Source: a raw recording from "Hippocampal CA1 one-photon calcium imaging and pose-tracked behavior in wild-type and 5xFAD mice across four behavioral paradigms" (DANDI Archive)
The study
A collection of 201 sessions from 47 mice in open fields and a contextual fear task, made for asking how CA1 cells represent place, movement, objects and context across days, genotypes and treatments. Dorsal CA1 of freely moving mice is filmed through a GRIN lens with a head-mounted miniscope. GCaMP6s (viral, CAG promoter) brightens as calcium rises in active neurons.

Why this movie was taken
It is one routine recording, not chosen for its content. Wild-type male F40, 11 months old, is on its first 5-min exposure to a fear-conditioning chamber, a week before any shock or injection in this task. The clip starts 175 s into the session and lasts 59.43 s (178 frames, about 0.34 s apart, each averaging 10 raw frames). Left: fluorescence, fixed contrast. Right: local dF/F above each pixel's 30th percentile, diffuse background removed, black 0 to white +29.7%; field-wide changes show only on the left. Pixels 2.5 µm; rigid motion correction; orientation may be rotated or mirrored. The animal is not visible; the authors scored freezing at 13.8-14.9 s, and a body motion index (2-s means) ranges from 73 to 770. Averaging hides faster events.

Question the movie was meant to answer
Where and when does calcium change across the CA1 field as the mouse explores the chamber, and does this relate to its movement or freezing?

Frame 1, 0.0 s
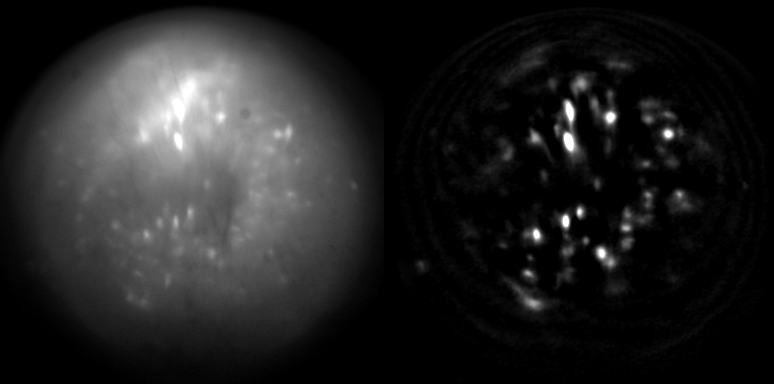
The cells here are neurons of dorsal CA1, mostly pyramidal cells packed into a thin layer, although the CAG promoter does not exclude interneurons or even glia. When a pyramidal cell fires, especially in bursts, voltage-gated channels admit calcium, GCaMP6s binds it and brightens, and the signal then takes a second or more to decay, so each bright soma reports recent firing rather than single spikes. In other CA1 recordings, only a minority of cells are active at once because inhibition is strong and many pyramidal cells fire only in particular places. A mouse meeting a new chamber is probably forming such a map, and this recording asks whether that activity follows movement or the one brief freezing bout.

At the start CA1 is already active, in a sparse, scattered pattern: roughly ten compact, soma-sized spots stand well above their own baselines, with dimmer ones between them and much of the field quiet. Two elongated neighbours are strongest, lying within tissue that is also bright in raw fluorescence, where dense expression or out-of-focus cells probably contribute. A faint process trailing from a nearby cell may be a dendrite. Dark streaks are probably vessels absorbing light. One frame cannot show whether these transients are rising or decaying, or link them to behaviour.

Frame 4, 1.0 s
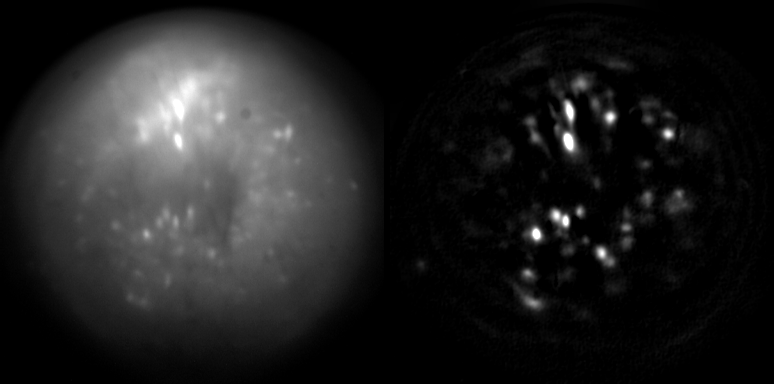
One more CA1 cell joins the active set: a soma that was quiet at the start, right beside an already bright cell in the lower cluster, lights up between 0.3 and 0.7 s and is slightly brighter by 1.0 s. An onset this abrupt fits a short burst of spikes letting in calcium faster than the cell can clear it. Its bright neighbour hardly changes, so the new signal is probably the cell's own rather than spillover. A weaker rise appears over the same interval next to the cell with the trailing process.

Most other active cells, including the two elongated ones, hold their signal. That fits slow GCaMP6s decay or continued firing, which one second cannot separate, and the strongest cells are at the display ceiling, hiding modest changes. Several dimmer cells on the opposite side of the dark streak fade a little, probably as calcium is cleared. CA1 is therefore changing cell by cell, with no field-wide surge in raw fluorescence. Freezing comes much later, so it cannot explain this onset.

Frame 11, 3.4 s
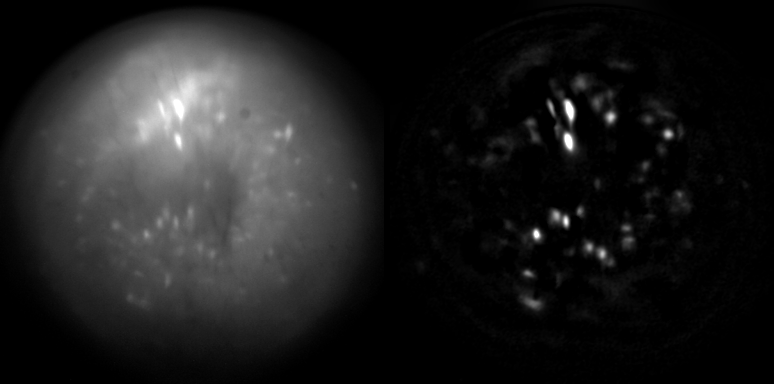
CA1 adds two more active cells while much of the earlier activity runs down, so the active set turns over cell by cell. Between 1.0 and 1.3 s a slender cell alongside the upper of the two elongated neighbours switches on. It strengthens until about 1.7 s, then holds, and it also stands out in raw fluorescence, so it is not a product of background removal. Between 2.0 and 2.7 s a second soma appears in the lower field, beside a cell that is itself fading. These opposite changes in neighbours argue against spillover and show that adjacent cells need not fire together.

Several other somata, including one of the close pair in the lower cluster, dim gradually over these two seconds. Their slow decline after faster onsets is what GCaMP6s should show once firing stops and calcium is pumped out. Diffuse raw fluorescence across the field also sinks, by about 7% since the start, without a matching displacement of the fixed speck. The clip may therefore open on the tail of a broader population event carried by neuropil and out-of-focus cells. The two elongated cells stay at the display ceiling and do not fall in raw fluorescence, so they are probably still firing. No freezing is scored here, and without the mouse's position a place-related cause remains a guess.

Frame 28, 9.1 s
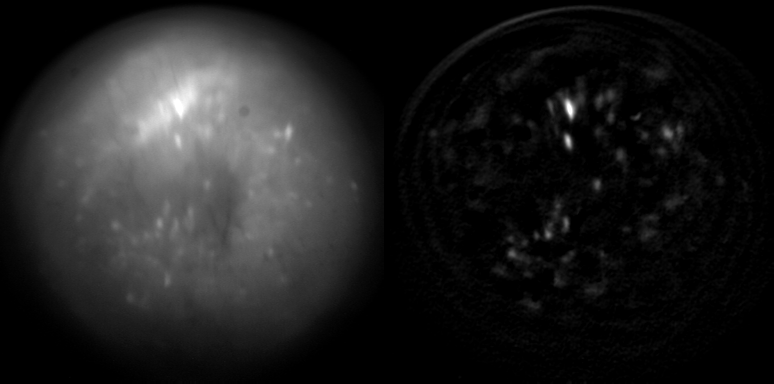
CA1 recruits a fresh, partly synchronous group of cells and then quietens. Between 4.4 and 5.4 s several spots brighten in separate places: beside the pair in the lower cluster, across from the two elongated cells, and in a softer patch on the opposite flank. Most of the rise comes in one 0.34-s step at 4.7 s, when diffuse raw fluorescence also starts a rise of about 4% with little displacement of the brain. A widespread rise with near-coincident somatic onsets suggests shared excitatory drive or a brief population burst, though sampling this slow cannot show synchrony of spikes. A broad, blurred patch near 7.1 s is probably out-of-focus cells or neuropil.

Most of these signals then sink over two to three seconds, as calcium is cleared. The slender cell also fades after 6.0 s. The upper elongated cell stays bright, whereas the lower one loses much of its raw signal by 8 s, so this pair is not locked together.

The last drop needs caution: a rim and a crescent at the fixed dark speck appear by 9.1 s, indicating that brain and optics shifted. Some fading, the brightening of a central spot that has been faintly active from the start, and the new spot in the lower field may therefore reflect motion. No freezing is scored yet.

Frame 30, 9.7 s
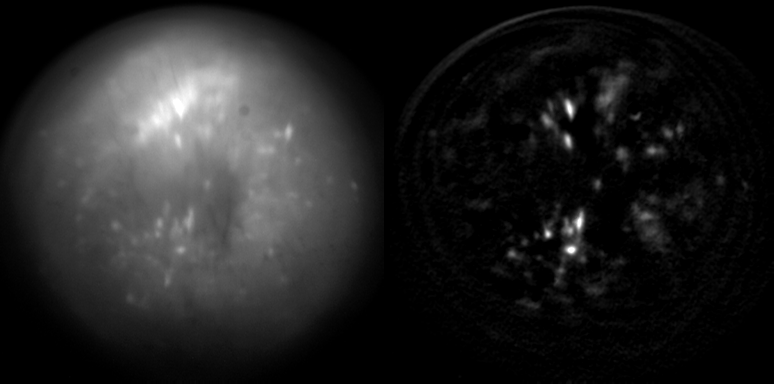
CA1 enters a second burst of recruitment, concentrated in the lower cluster. One soma brightens by 9.4 s. By 9.7 s an elongated cell nearby and a compact soma below it, only faint at 9.4 s, are among the brightest in the field. Both also stand out in raw fluorescence. The brain shifts most at 9.4 s and is already easing back at 9.7 s, so the shift does not match the appearance of these two cells. Rises this steep fit spike bursts driving calcium entry faster than pumps can remove it.

Weaker signals appear almost together beside the elongated pair and on the opposite flank, while two cells near that flank dim. Broad, soft patches also brighten there and above, probably from out-of-focus cells or neuropil, and raw fluorescence over the whole field is about 7% above its level at 8 s, although the shift may add to that. Such scattered, near-coincident onsets suggest shared excitatory input, perhaps a population burst, but each frame's averaging hides the spike order.

The burst falls in the 8-10 s window, when the body-motion index is the highest of the clip, so vigorous movement is a candidate cause of the shift and perhaps of the recruitment. It precedes scored freezing by about four seconds, so freezing itself did not trigger it.

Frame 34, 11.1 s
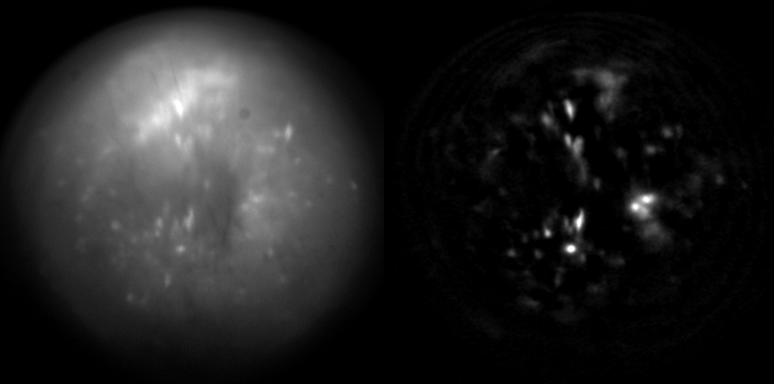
CA1 recruits a new, tightly timed group of cells on the opposite flank while the lower cluster keeps its signal. Between 10.7 and 11.1 s at least two adjacent somata there go from faint to among the brightest in the field, and both also appear in raw fluorescence. In the same step a cell switches on beside the lower elongated neighbour, with a dim tail that could be its dendrite or a blurred, deeper cell. A soft band also extends the diffuse patch above. Onsets this close together in separate places again suggest shared input, though spike order is hidden.

The compact soma and elongated cell of the lower cluster stay bright for over a second, from slow GCaMP6s decay or continued firing, while several cells between the flank and the elongated pair fade. The crescent at the fixed speck is nearly gone by 10.4 s, yet the central spot persists, so that spot now looks more like calcium than motion. Freezing is still almost three seconds away.

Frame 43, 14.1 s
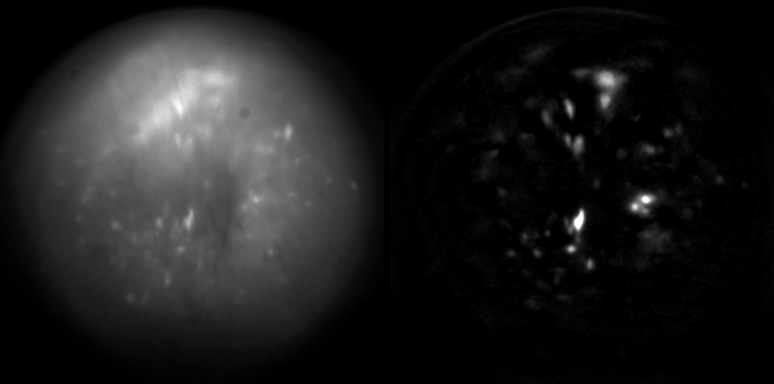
CA1 recruits a third scattered group before freezing begins. Between 12.1 and 12.8 s, the elongated cell of the lower cluster jumps to the display ceiling, a small soma below the cluster switches on, and a compact cell emerges within the diffuse upper patch, which also brightens. The elongated cell brightens in raw fluorescence too. Its second rise must come from renewed firing, because slow GCaMP6s decay could only lower the signal.

The compact soma beside it instead fades steadily through 14.1 s, as expected once spiking stops and calcium is extruded. The flank pair peaks near 11.4 s, then declines slowly. The tail below the lower elongated neighbour disappears faster than its soma, fitting either rapid clearance from a thin dendrite or a separate, deeper cell.

At 14.1 s, just inside scored freezing, no new cell appears and most signals sag. That decline began earlier, and a faint rim and speck crescent suggest a small shift, so freezing cannot be credited.

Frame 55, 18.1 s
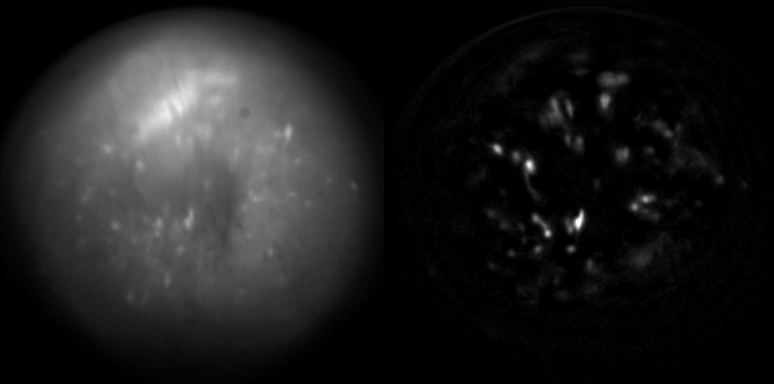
CA1 shifts its activity to a part of the field that had been mostly quiet, on the far side from the flank pair. During scored freezing, by 14.8 s, one soma above the flank pair clearly strengthens, and softer rises appear beside that pair and at the edge of the diffuse upper patch, so recruitment continues at about its usual pace. After freezing ends, a lower-cluster cell switches on by 15.4 s and peaks near 16.1 s. It sits where the first soma of the 9.4 s burst brightened, so it is probably the same cell firing again. Two neighbouring somata in the quiet area follow by 16.8 s, and a third between 17.5 and 18.1 s. The brightest of these also appear in raw fluorescence, so the rim and crescent that come and go do not explain them.

The third cell lights up together with a long, curved process, probably its dendrite, faintly visible at 17.5 s. Back-propagating spikes or dendritic calcium entry could do this, but these frames cannot show where calcium rose first. The flank pair and the core of the diffuse upper patch keep fading as calcium is cleared, while the lower cluster's elongated cell remains bright.

These staggered onsets fit cells with separate triggers, perhaps successive places or renewed movement. Similar recruitment occurred before freezing, so one bout cannot establish a link.

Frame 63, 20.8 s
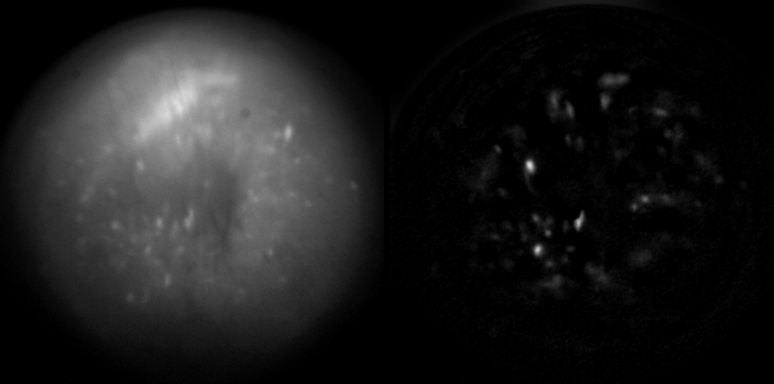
CA1 now runs down most of its earlier activity while two cells fire again or anew. The soma with the curved process dims by 19.1 to 19.5 s, then it and the process brighten together at 19.8 s. Its outlying neighbour keeps fading, so a focus change is an unlikely cause; renewed firing probably brought calcium back into both compartments. By 20.8 s both have lost about 15% of this second peak in raw fluorescence. The shared rise and parallel early decline support the reading that the process is a dendrite of this cell, though no difference in clearance between the compartments shows yet.

In the same half of the field, a dim soma below the small cluster there jumps to bright between 19.8 and 20.5 s and holds, as a fresh burst would do. The lower cluster's elongated cell finally declines from its ceiling, and the flank pair keeps weakening, as expected when calcium extrusion outpaces entry.

The soft band beside the flank pair at 20.8 s was also faintly lit near 15 s, so out-of-focus cells or neuropil are a likely source, although a bright rim at 20.8 s means motion may contribute. No freezing is scored here.

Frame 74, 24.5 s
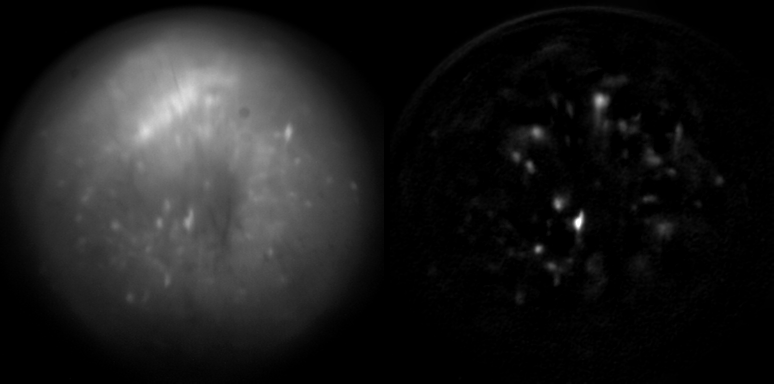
CA1 first activates cells one at a time, then recruits several together. A soft-edged soma near the lower cluster's elongated cell is faint at 22.2 s and clear by 22.8 s, then stays lit, suggesting a burst followed by slow GCaMP6s decay. Meanwhile the soma with the curved process keeps fading. By 22.8 s its process has fallen in raw fluorescence to about a third of its level at 20.1 s, while the soma keeps roughly 60%. That fits faster clearance from a thin branch, which has more membrane per volume.

Between 23.8 and 24.5 s the elongated cell, which had been declining, jumps back to the display ceiling and brightens in raw fluorescence, so it has fired again. Over the same step a cell beside the diffuse upper patch strengthens with a streak trailing from it, perhaps a dendrite. Two spots also sharpen within a hazy area above the curved-process cell. The shift-related rim was already strong at 23.8 s, before the jump, so motion cannot easily explain it, though it may affect the hazier signals. Shared input is plausible; freezing is not scored here.

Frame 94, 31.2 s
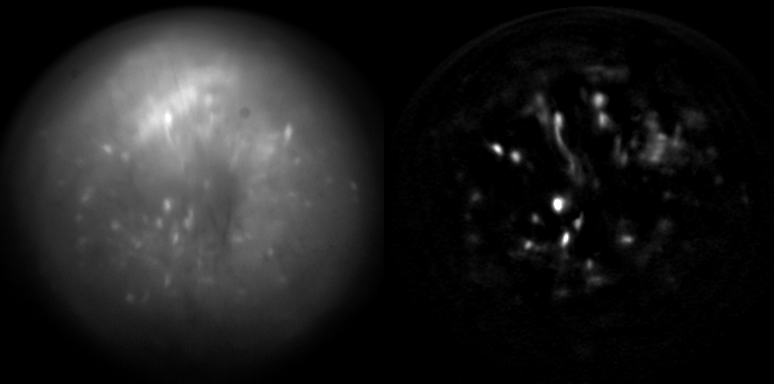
CA1 recruits two scattered groups, one around 25-26 s and a broader one around 31 s. The soft-edged soma, moderately active at 24.5 s, is close to the display ceiling one frame later, so it has fired strongly again beside the still-bright elongated cell. Between 25.2 and 26.2 s a lower-field soma and two neighbouring somata beside the raw-bright tissue also switch on. These two occupy the same sites as the neighbours that lit up together by 16.8 s. They fade by 29.2 s and jump together again by 30.2 s. The shift-related rim is strong then, but they remain bright when it weakens. Repeated joint firing of this pair suggests a shared input or similar tuning. The elongated cell fades from about 26.9 s as calcium is cleared.

Between 30.2 and 31.2 s, a soma within the raw-bright tissue lights up with a long, curved process, and both appear in raw fluorescence. The process is probably an apical dendrite filled by back-propagating spikes or local calcium entry; which compartment led is unresolved. A compact cell below the elongated one also switches on, and a hazy, striped patch brightens across the field, probably out-of-focus cells or neuropil. Diffuse raw fluorescence rises with them, so this spread suggests shared input, again without scored freezing.

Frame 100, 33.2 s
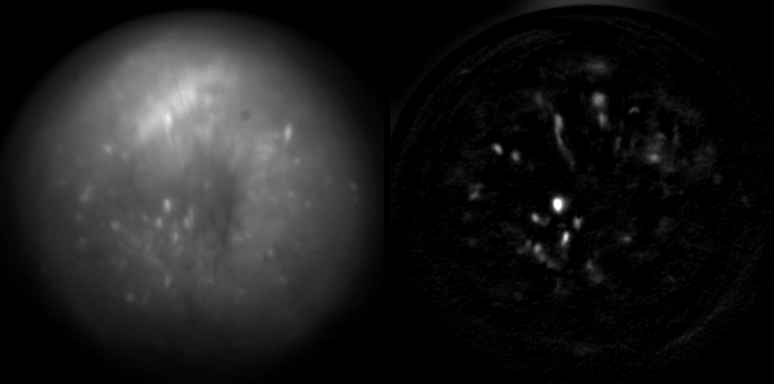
CA1 lets most of the recent group run down while a few cells still join. In the lower cluster, a cell beside the soft-edged soma brightens with a short extension between 31.2 and 31.9 s, and a soma farther down appears at 31.9 s next to one already active. Both then hold, as expected if a burst is followed by slow GCaMP6s decay. A compact spot also emerges within the hazy striped patch, peaks near 31.9 s and fades, so at least one focused cell probably contributes to that blurred signal.

The soma with the long, curved process dims gradually, and its process loses its far end first. The thin distal branches probably clear calcium sooner, or lie out of focus. The pair beside the raw-bright tissue also fades, while the soft-edged soma stays at the display ceiling, probably still firing. The sharper dimming at 33.2 s coincides with a strong rim and speck crescent, so motion contributes. No freezing is scored.

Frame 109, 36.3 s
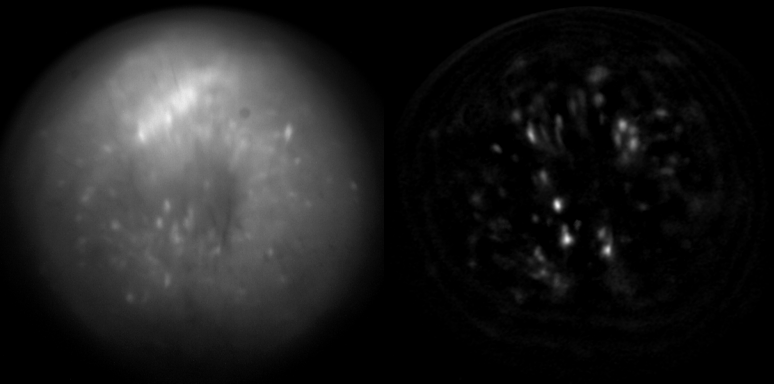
CA1 passes through a partial lull, then recruits another scattered group. By 34.2 s two touching somata beside the hazy striped patch switch on, and they strengthen by 34.9 s although the shift-related rim has faded, so calcium entry is the better explanation. A slender structure also appears alongside the long, curved process. It is probably a dendrite or slender cell of a second neuron, and both fade slowly together.

Meanwhile the soft-edged soma gradually shrinks from its ceiling, and most of the lower cluster dims, as expected when calcium extrusion outpaces entry.

Between 35.6 and 36.3 s, the fading cell below the soft-edged soma rebounds, with a slightly broader outline that may include a neighbour. Two cells next to the dark streak switch on, as does one at the edge of the raw-bright tissue, which also brightens in raw fluorescence. More somata join the pair by the striped patch. Faint rings suggest slight motion, but continued fading elsewhere argues against a general focus change. Shared excitatory drive is plausible, again without scored freezing.

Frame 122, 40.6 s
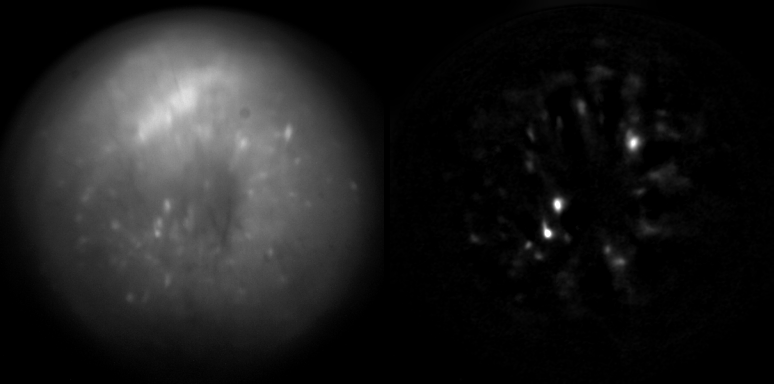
CA1 narrows from a broad active group to a few strongly firing cells. From 36.3 to 38.3 s the cells next to the dark streak, the rebounded cell below the soft-edged soma and the curved-process cell fade together, as calcium extrusion outpaces entry. The cell at the edge of the raw-bright tissue instead holds its signal until about 38.3 s before fading, so its firing probably continued longer. One lower-field soma switches on by 37.6 s, then declines slowly.

Three cells then take over in sequence. By 38.6 s one of the somata beside the striped patch brightens sharply while its neighbours stay much dimmer. The soft-edged soma, still fading at 38.3 s, recovers by 39.3 s and is near the display ceiling by 40.0 s, so it must have fired again. A soma just below it, faint until 40.0 s, jumps to the ceiling by 40.6 s with a short process, probably a proximal dendrite. It is the same lower-cluster cell that fired near 16 s.

All three stand out in raw fluorescence, and the last onset comes as the rim weakens, so motion is an unlikely cause. Strong inhibition could keep the active set this small, but that is a guess. No freezing is scored.

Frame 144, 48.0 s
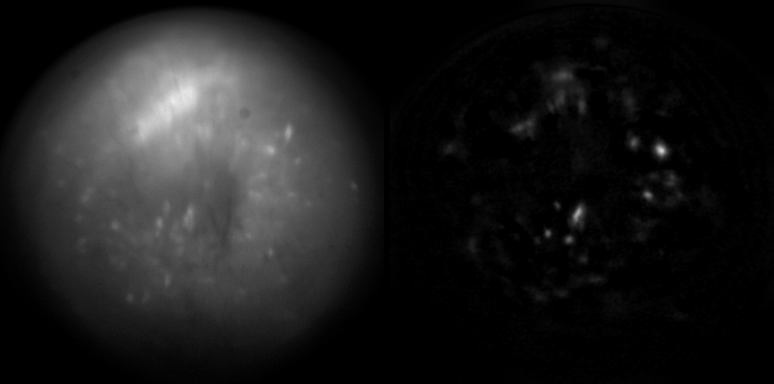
CA1 lets its three dominant cells run down and hands activity to neighbours. The soft-edged soma, the soma below it and the bright cell beside the striped patch all fade from 40.6 to 48.0 s. So long a decline probably includes tapering firing as well as calcium extrusion.

An elongated signal beside the soft-edged soma brightens weakly by 41.6 s and has nearly faded by 44.3 s, then jumps to the display ceiling by 45.3 s. It is centred about 20 µm from the elongated cell that fired between 9.7 and 28 s, while nearby somata keep their positions, so it is probably an overlapping neighbour. A compact soma below it switches on first, at 44.7 s. That soma lies about 20 µm from the compact cell that was bright near 9.7 s and matches the one that rebounded by 36.3 s. This is therefore not a repeat of the earlier pairing, but different cells in the same cluster. Near-coincident firing within it suggests shared input, although the compact soma fades sooner. A neighbour of the striped-patch cell also appears by 45.0 to 45.7 s and strengthens by 48.0 s as its partner weakens.

The elongated signal and the striped-patch neighbour stand out in raw fluorescence and outlast the strongest rim, which argues for calcium entry over motion. Blurred signals on the flank at 46.7 s and around the raw-bright tissue at 48.0 s are probably out-of-focus cells or neuropil. No freezing is scored, and without the mouse's position, successive place fields remain a guess.

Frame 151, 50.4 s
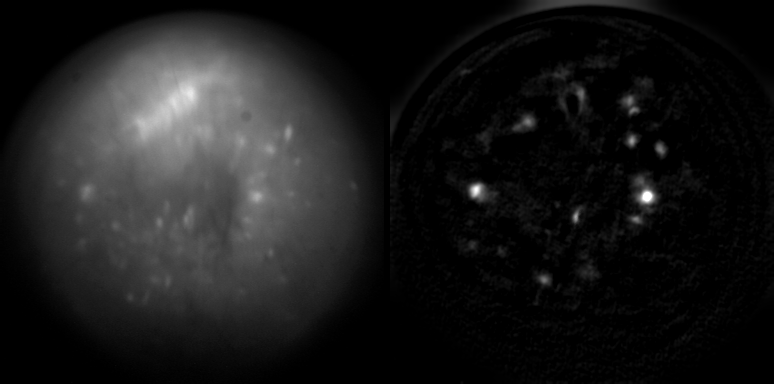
CA1 hands its strongest activity to two widely separated cells. Between 49.0 and 49.7 s, a soma across the dark streak from the lower cluster, weakly active since 48.0 s, jumps to the display ceiling, while a cell near the far edge on the lower cluster's side goes from faint to clear and keeps strengthening to 50.4 s. Both also emerge in raw fluorescence. The first sits where the upper flank cell was bright near 11 s, once the small local shift is allowed for, so it is probably the same neuron firing again. Shared drive could pair the two, but the sampling cannot establish synchrony.

By 50.0 s weaker cells join below the ceiling-bright soma and in the lower field. Meanwhile the elongated lower-cluster signal brightens once more between 48.0 and 49.0 s, then fades as calcium is cleared. The brightest cell at 48.0 s also declines, while its dimmer neighbour rises until 49.0 s.

These onsets come as the body-motion index falls to the lowest values of the clip. The fixed speck is displaced most here, a ring marks a vessel near the raw-bright tissue, and diffuse raw fluorescence falls by several percent, so brain or focus displacement contributes. The dimming could also include quieter neuropil. No freezing is scored.

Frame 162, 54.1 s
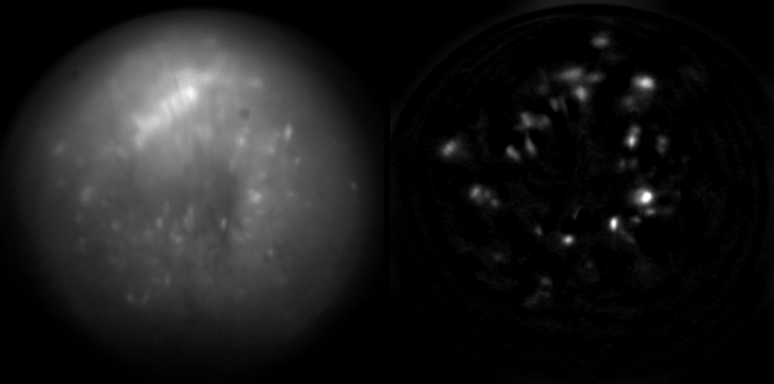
CA1 builds a broader active group over about three seconds, while the body-motion index stays low. By 51.7 s, two neighbouring somata beside the raw-bright tissue and one in the dark streak have switched on, while a cell above the opposite flank strengthens. One of the neighbours belongs to the pair that fired together at 16.8, 26 and 30 s, but its old partner stays silent this time, so their coupling is not fixed. The other has a curved process, faint at 51.0 s, clear by 51.7 s and nearly gone by 52.7 s, probably another dendrite; its soma also dims substantially.

A cell at the far edge follows by 52.7 s. The compact soma of the lower cluster fires again at 53.4 s, peaks at 53.7 s and is already weakening at 54.1 s. These staggered onsets fit successive inputs better than a single synchronous burst.

The brain stays displaced and the field stays dim through these three seconds, with the vessel ring still visible, so a focus change may favour some cells. Several recruits nevertheless rise sharply and decay on their own schedules in raw fluorescence while the displacement persists, which favours calcium entry.

The ceiling-bright soma beyond the streak stays lit, probably through repeated firing, while its earlier far-edge partner fades and the elongated lower-cluster signal nearly vanishes. Their divergence weakens the idea of sustained shared drive. No freezing is scored.

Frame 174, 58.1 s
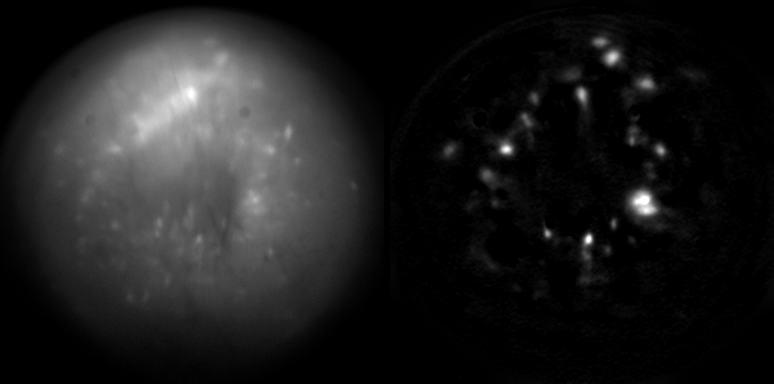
CA1 first recruits cells one by one, then adds a scattered group almost together. A soma beside the raw-bright tissue brightens by 55.4 s and then fades. By 56.1 s a neighbour touching the ceiling-bright soma beyond the streak has fired, and a soma at the raw-bright tissue strengthens with a broad process, probably an apical dendrite. That process pales by 58.1 s while its soma stays lit, again fitting faster clearance from a thin branch.

Between 57.4 and 58.1 s, separate cells jump near the top of the field, beside the raw-bright tissue and in the lower field, and another cell joins the pair beyond the streak. Several also emerge in raw fluorescence, favouring calcium entry, although shifting dark specks show some motion and scattered light may enlarge the merged group. Such near-coincident onsets suggest shared drive.

The soma in the streak and the pair on the far flank meanwhile fade as calcium is cleared. With no freezing scored, recruitment continues to occur outside freezing.

